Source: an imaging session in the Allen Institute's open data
# A motor cortex neuron that fires after the drink

A mouse finishes a drop of water with a run of fast licks. Then, if the spout stays near, it goes on touching it about once a second. In the motor cortex of one mouse, a neuron behaved very differently during these two kinds of licking. It stayed nearly silent as fast licking began, came on as the drink ended, and then burst with the slow licks.

This neuron, cell A, had been wired to a brain-computer interface, so that its activity brought the water spout to the mouth. It was badly suited to the job, because it fired after the reward it was supposed to earn. After 27 minutes the experimenters handed control to a neighbour, cell B, and the reward rate doubled. Yet neither cell changed much. Both held their places in the sequence of behaviour, and performance improved with no sign of learning in the neuron that controlled it.

## The circuit and the task

The cells lay 125 micrometres deep in primary motor cortex, near the top of layer 2/3, in a female mouse about four months old. Their signals are taken to come from the red calcium indicator jRGECO1a, which in these mouse lines is found mainly in excitatory pyramidal neurons (PLoS One, 2018; PMC6181368). Activity is given here as percentage brightening above a cell's resting level, a stand-in for firing. The mouse was also prepared for labelling noradrenaline neurons, but none of these signals can be assigned to their axons.

Twenty hand-picked spots were followed at 19 frames a second. Thirteen are treated as cells. Six others, mostly small bright specks, seemed to follow movements of the brain, and one was too small to be useful.

Each trial began with the spout pulling away and a sound. Whenever the controlling cell was brighter than a threshold, the spout stepped closer, and more brightness meant faster steps. If it covered 7 millimetres within 10 seconds, a lick released water. After a reward, the next trial waited at least 4.1 seconds, and longer if the controlling cell had not gone quiet. Cell A had control for 95 trials, of which 77 were rewarded. After a break of under four minutes, cell B had control for 137 trials, of which 128 were rewarded.

In other work with this task, mice learned within minutes, and the controlling neuron's activity roughly doubled by the fortieth trial while most neighbours changed little (Daie and colleagues, bioRxiv preprint, 2026; PMC12991118). This mouse licked ahead of the water from the start and probably knew the routine, but its training history is not available.

## Cell A belongs to the end of the drink

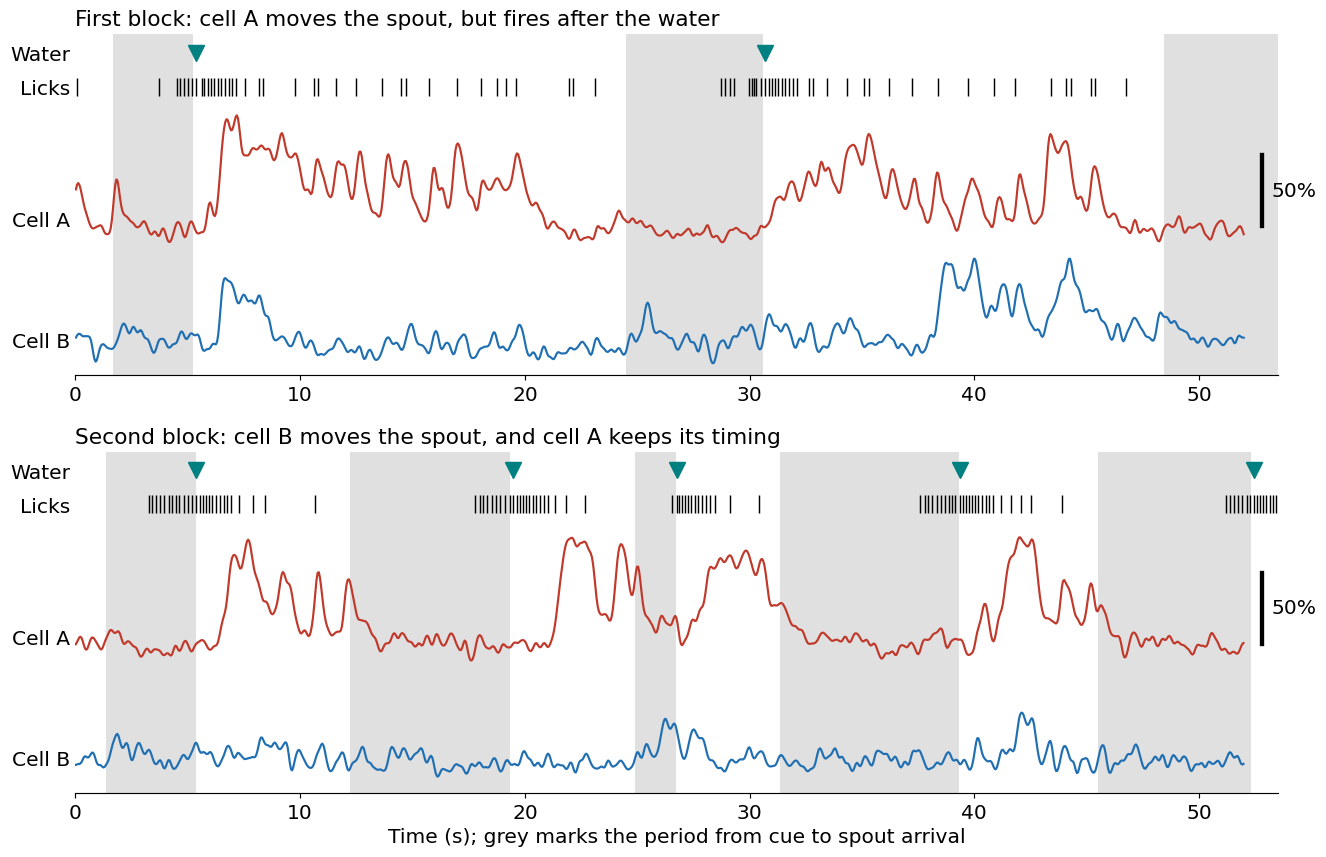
Cell A was the most active cell recorded, and almost all of its activity came at the wrong time. While it had control, it was active (more than 15% above rest) for about 3% of the time between cue and spout arrival. It was active for 57% of the remaining time. It brightened by more than 30% after 186 of the session's 205 rewards. The response was slow to come: it typically reached half its height 1.7 seconds after the water, and the average peaked at 40 to 45% after 2.5 to 2.8 seconds.

The task itself could have produced part of this pattern, since trials waited for cell A to go quiet. The second block removes that worry. The cell then controlled nothing, yet it was active for 11% of trial time and 56% of the rest. In the two seconds after a drink it averaged 42% when it had control and 38% when it did not.

So cell A had ample activity to move the spout. Played through the spout's control rule, its activity from 1.5 seconds after a reward would have won a trial in a median of 0.9 seconds. Trials begun at random moments would have taken 3.1 seconds, and those begun at the real cues took about 6. The likely explanation is that the cell's strongest inputs are tied to a stage of drinking that the mouse reaches only after it has been paid.

## Slow licks come with bursts

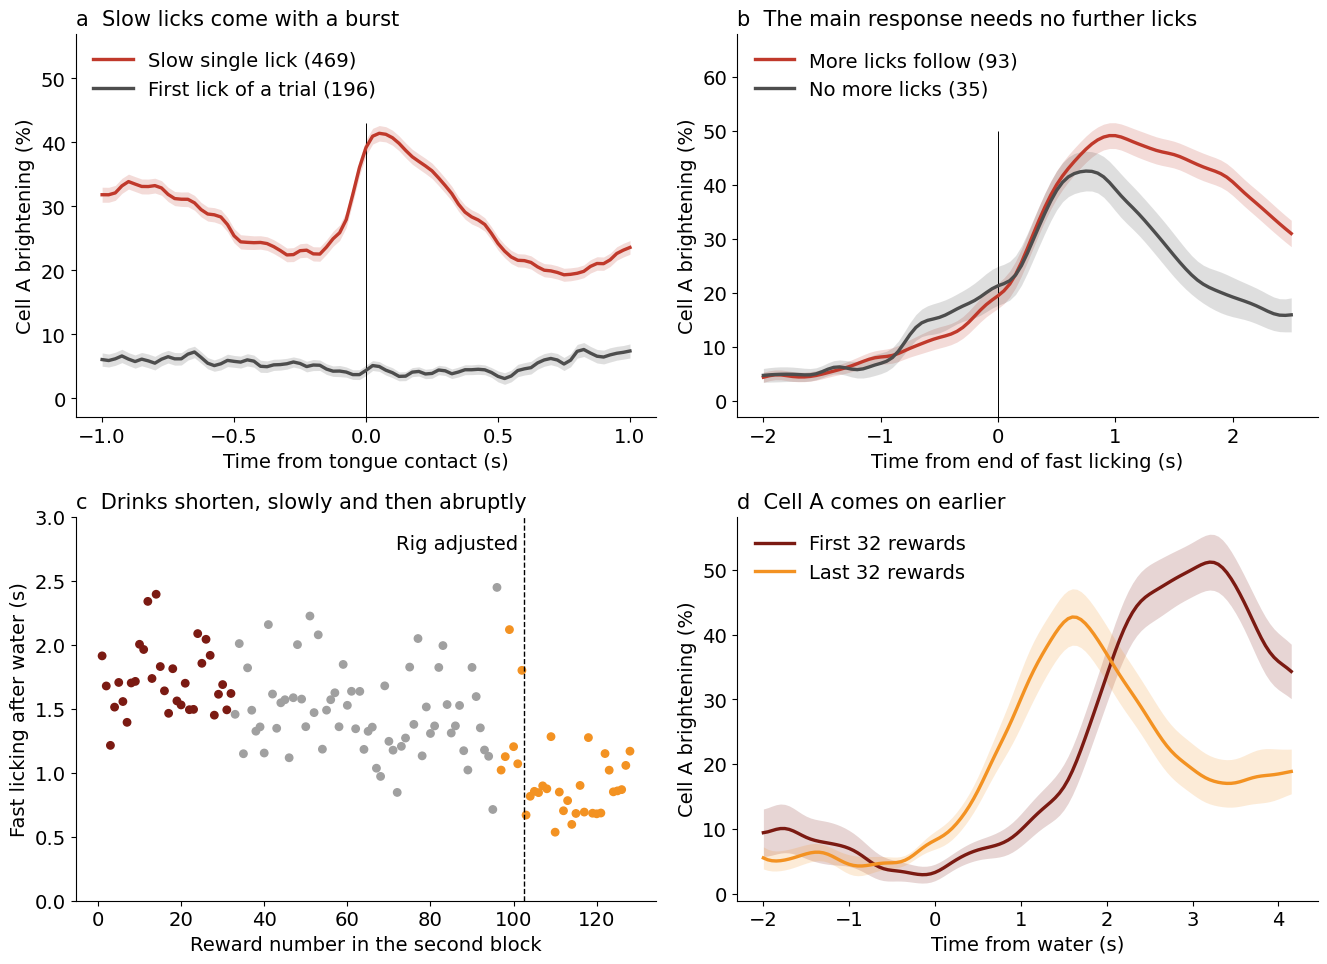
The mouse licked in two rhythms. Fast licking, at about six per second, began as the spout approached and carried on through the drink. Afterwards came slow licks, a median of 0.94 seconds apart.

Across 469 isolated slow licks, cell A jumped by an average of 17 percentage points, and it rose on 80% of them (panel a; shading in the figures shows standard errors). The rise began about a tenth of a second before the tongue touched, peaked within about a tenth of a second after, and was gone within roughly 0.6 seconds. The first lick of a trial, a briefer touch on a spout that was usually still approaching, brought no rise: −1 point over 196 licks. Knowing when the slow licks occurred raised the share of the cell's variance that could be predicted, in held-out stretches of the session, from 32% to about 40%. Knowing the fast licks added about one point.

The bursts did not tire. In the first block they measured 15 points at 3 to 6 seconds after the water and 18 points beyond 10 seconds. Brain movement is an unlikely source. The brain shifted in depth by 1 to 2 micrometres around the time of reward, when cell A was still quiet. That movement shares the drinking cycle and predicted up to a fifth of the cell's variance, but the movement-sensitive specks predicted only 4 to 7%.

The bursts rode on a larger response that needed no further contact with the spout. After 35 drinks in the second block, the mouse did not touch it again for two seconds. Cell A still averaged 31% over that time, against 41% when more licks followed (panel b).

Whether the cell needs water itself is unclear. It stayed quiet through nine of ten bouts of dry licking on failed trials, but those bouts ran on until the trial ended, and the next cue came about a second later. It also fired in two short recordings before the task, being active for 6% of one and 42% of the other, though what the mouse was doing then is unknown.

Cell A therefore does not simply report tongue contact or the moment water arrives. Its early rise suggests a signal related to movement, whether a command or feedback from the opening mouth. One guess is that it takes part in clearing the mouth or swallowing, with the slow lick as a part of that act that only sometimes reaches the spout. Deeper neurons in mouse motor cortex are known to influence a swallowing muscle (Nature Communications, 2023; PMC9925820), but swallowing was not measured here. A paw or face movement that accompanies the slow licks would fit too.

## As drinks shorten, the cell comes on earlier

During the second block the mouse spent less and less time on each drop. From the first 32 rewards to the last 32, fast licking after the water shrank from a median of 1.7 seconds to 0.9, although its peak rate was unchanged (panel c). About half of that change was gradual, perhaps because the mouse was becoming sated. The rest came abruptly, 26 rewards from the end, just as the field of view was re-centred and an electrical blip that had accompanied the water valve stopped. Something at the rig may have made the drops smaller.

Whatever shortened the drinks, cell A moved with them. Its time to half height fell from 2.0 seconds to 0.9 (panel d), while its response after the drink declined more modestly, from 41% to 33%.

A fixed delay after reward cannot explain that shift. The cell more probably follows the switch from one mouth movement to the next, whenever it happens. The link was loose on single trials, however. The rank correlation between the end of the drink and the cell's onset was 0.29 in the first block and 0.45 in the second. With slow trends set aside these fell to 0.27 and below 0.2, the latter no longer distinguishable from chance. The cell also often began to rise before the last fast lick, so the end of licking is only a rough marker of whatever drives it.

## A new trial silences the cell, and noise earns the water

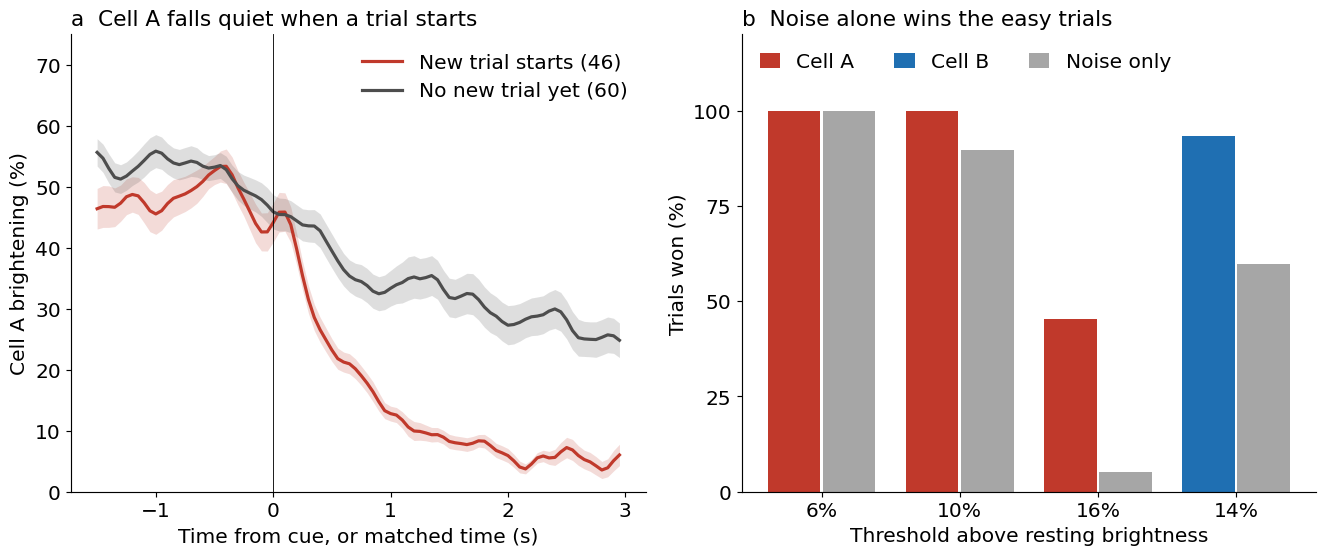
In the second block, trials no longer waited for cell A, and 46 began while it was still strongly active. After a brief flicker, it fell from 51% to 9% within one to two seconds of the cue (panel a). At the same delay after reward, and from the same starting level, it fell only to 33% if no trial began. Most of those comparison cases come from the first block. Within the second block alone, the extra fall after a cue was about 17 points.

The sound and the departing spout thus appear to end the state in which cell A fires. They might recruit local inhibition. More simply, they might interrupt the mouth movements and remove the cell's drive. Either way, the event that had asked cell A for activity tended to turn it off.

How, then, did the mouse win its first 41 trials in a row? The threshold sat only 6% above the cell's resting brightness, while the measurement flickered by about 10% from frame to frame. That flicker was enough to nudge the spout along. A simulated silent cell with the same noise won virtually all of those trials, in a median of 5.5 seconds against the real 4.8 (panel b). Over the whole first block, only 15% of the spout's steps came while cell A was active.

The experimenters twice raised the threshold to about 16% above rest. The mouse won 1 of 8 trials the first time and 14 of 25 the second. In between, at 10%, it won all 21, as noise alone nearly would have. Winning 15 of the 33 hard trials is better than the 5% expected from noise, although the expectation climbs to about a quarter if the resting level was underestimated by just 2%. Cell A's average during trials also crept up, from 3.3% in the first third of the block to 5.4% in the last. This could be the beginning of learning. But cell B, which then controlled nothing, rose as well, from 10% to 14%, so a general change in effort or arousal would serve equally.

A plausible reason for so little change is that the early rewards carried almost no information. Water came whether or not the cell fired, and the cell's real bursts mostly just postponed the next trial.

## Cell B could do the job before it was asked

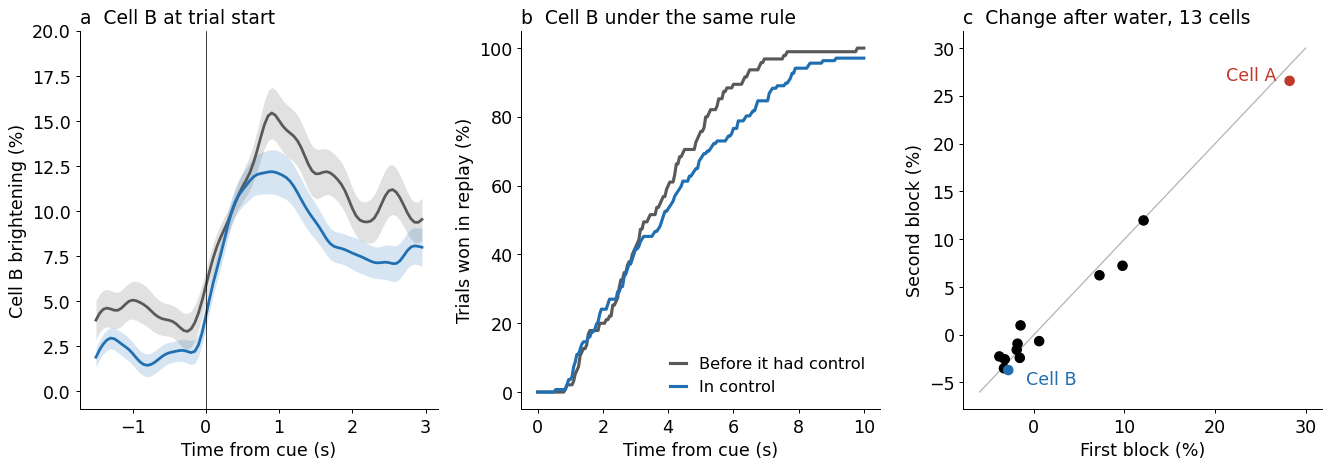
Cell B had more useful habits. It was low before the cue, even before the rule required it, and rose to an average peak about 0.9 seconds afterwards (panel a). This was a modest lift. A quarter to a third of it also appeared in nearly silent neighbours and may be background glow from surrounding fibres. Large bursts followed only about a third of cues, little more often than at random moments.

Under cell B's control the mouse won 93% of trials, with the spout arriving in a median of 4.0 seconds. Noise alone would have won about 60% and taken 9.3, though a 2% error in resting level would move that share anywhere from about a quarter to four fifths. As the rule dictates, trials with more early activity finished sooner (rank correlation −0.70), a relation absent before the cell had control (0.00).

All the activity needed was there beforehand. Shortly after the cue, cell B averaged 13% in the first block and 11% in the second, with no upward trend across its 137 trials in control. Played through the later control rule, with its resting brightness matched, its first-block activity would have won all 95 trials in a median of 3.4 seconds. Its second-block activity, treated the same way, won 97% in 3.8 seconds (panel b). The experimenters may have chosen the cell because it looked good, which would flatter the first block, but that cannot explain the lack of growth during the second. The cue response itself mattered little: trials begun at random moments would also have been won more than 90% of the time, at most about a second more slowly.

Even so, rewards rose from 2.9 to 5.6 per minute. About three quarters of the time saved per reward came between trials. Cell A's after-drink activity had stretched the wait from water to the next cue to a median of 10.4 seconds, and once to 45. Under cell B the wait was 4.6 seconds, close to the minimum. The gain came mainly from choosing a neuron that fired often but did not keep firing after the drink. Daie and colleagues note that neurons with responses to the start of a trial can already support good performance, and they avoided such cells when studying learning. Here cell B was probably under little pressure to change.

## The neighbours keep their places too

The handover left the responses to water intact. Across the 13 cells, the change in brightness after water was almost the same in the two blocks (panel c; correlation 0.99, or 0.97 without cell A). That agreement rests on the four cells that brightened, cell A and three others. The remaining nine changed by 4 points or less, mostly a slight dimming that may be shared background.

Two cells acted with cell A. They peaked 2 to 2.6 seconds after the water and jumped by about 10 and 7 points with each slow lick. Their correlations with cell A were about 0.73 and 0.4 to 0.55, where the typical pair of cells reached 0.1 or less. The closer partner still correlated at about 0.57 after allowing for cues, rewards and licks, so the two share something those events do not capture. They may be a small group with common input. Both partners were about a third the size of cell A or less, however, and could be its dendrites or spots catching its light.

Another cell marked the drink itself. It peaked 1.4 seconds after the water in both blocks, more than a second before cell A, and the two were only weakly correlated (0.07 and 0.18). Together with cell B, these cells outline a loose sequence: trial start, drinking, then the slow movements afterwards. Nothing here shows that one stage excites the next. Each could be following the behaviour through its own inputs.

The eight cells not yet described were sparse. They produced between 0.06 and 1.2 clear calcium events a minute, compared with 10 or more for cell A and 7 or more for cell B, though small events would have been lost in the noise. One placed 45 of its 60 events between cue and spout arrival, a period that made up 42% of the time. Another packed 11 of its 28 events into a single 32-second spell. Such spells may mark rare movements or passing rises in excitability.

## What this session suggests

These are 13 chosen cells in one mouse over 50 minutes, and they cannot say how common a cell like A is. They do show that a signal which looks like a late response to reward can shift with the length of the drink and carry bursts timed to single licks. They also show two neurons keeping their places in behaviour as each gained or lost control over water. A reasonable guess is that a neuron's existing place in behaviour sets how easily it can be recruited, and that a cell which fires mainly after drinking is among the hardest to use for earning a drink.

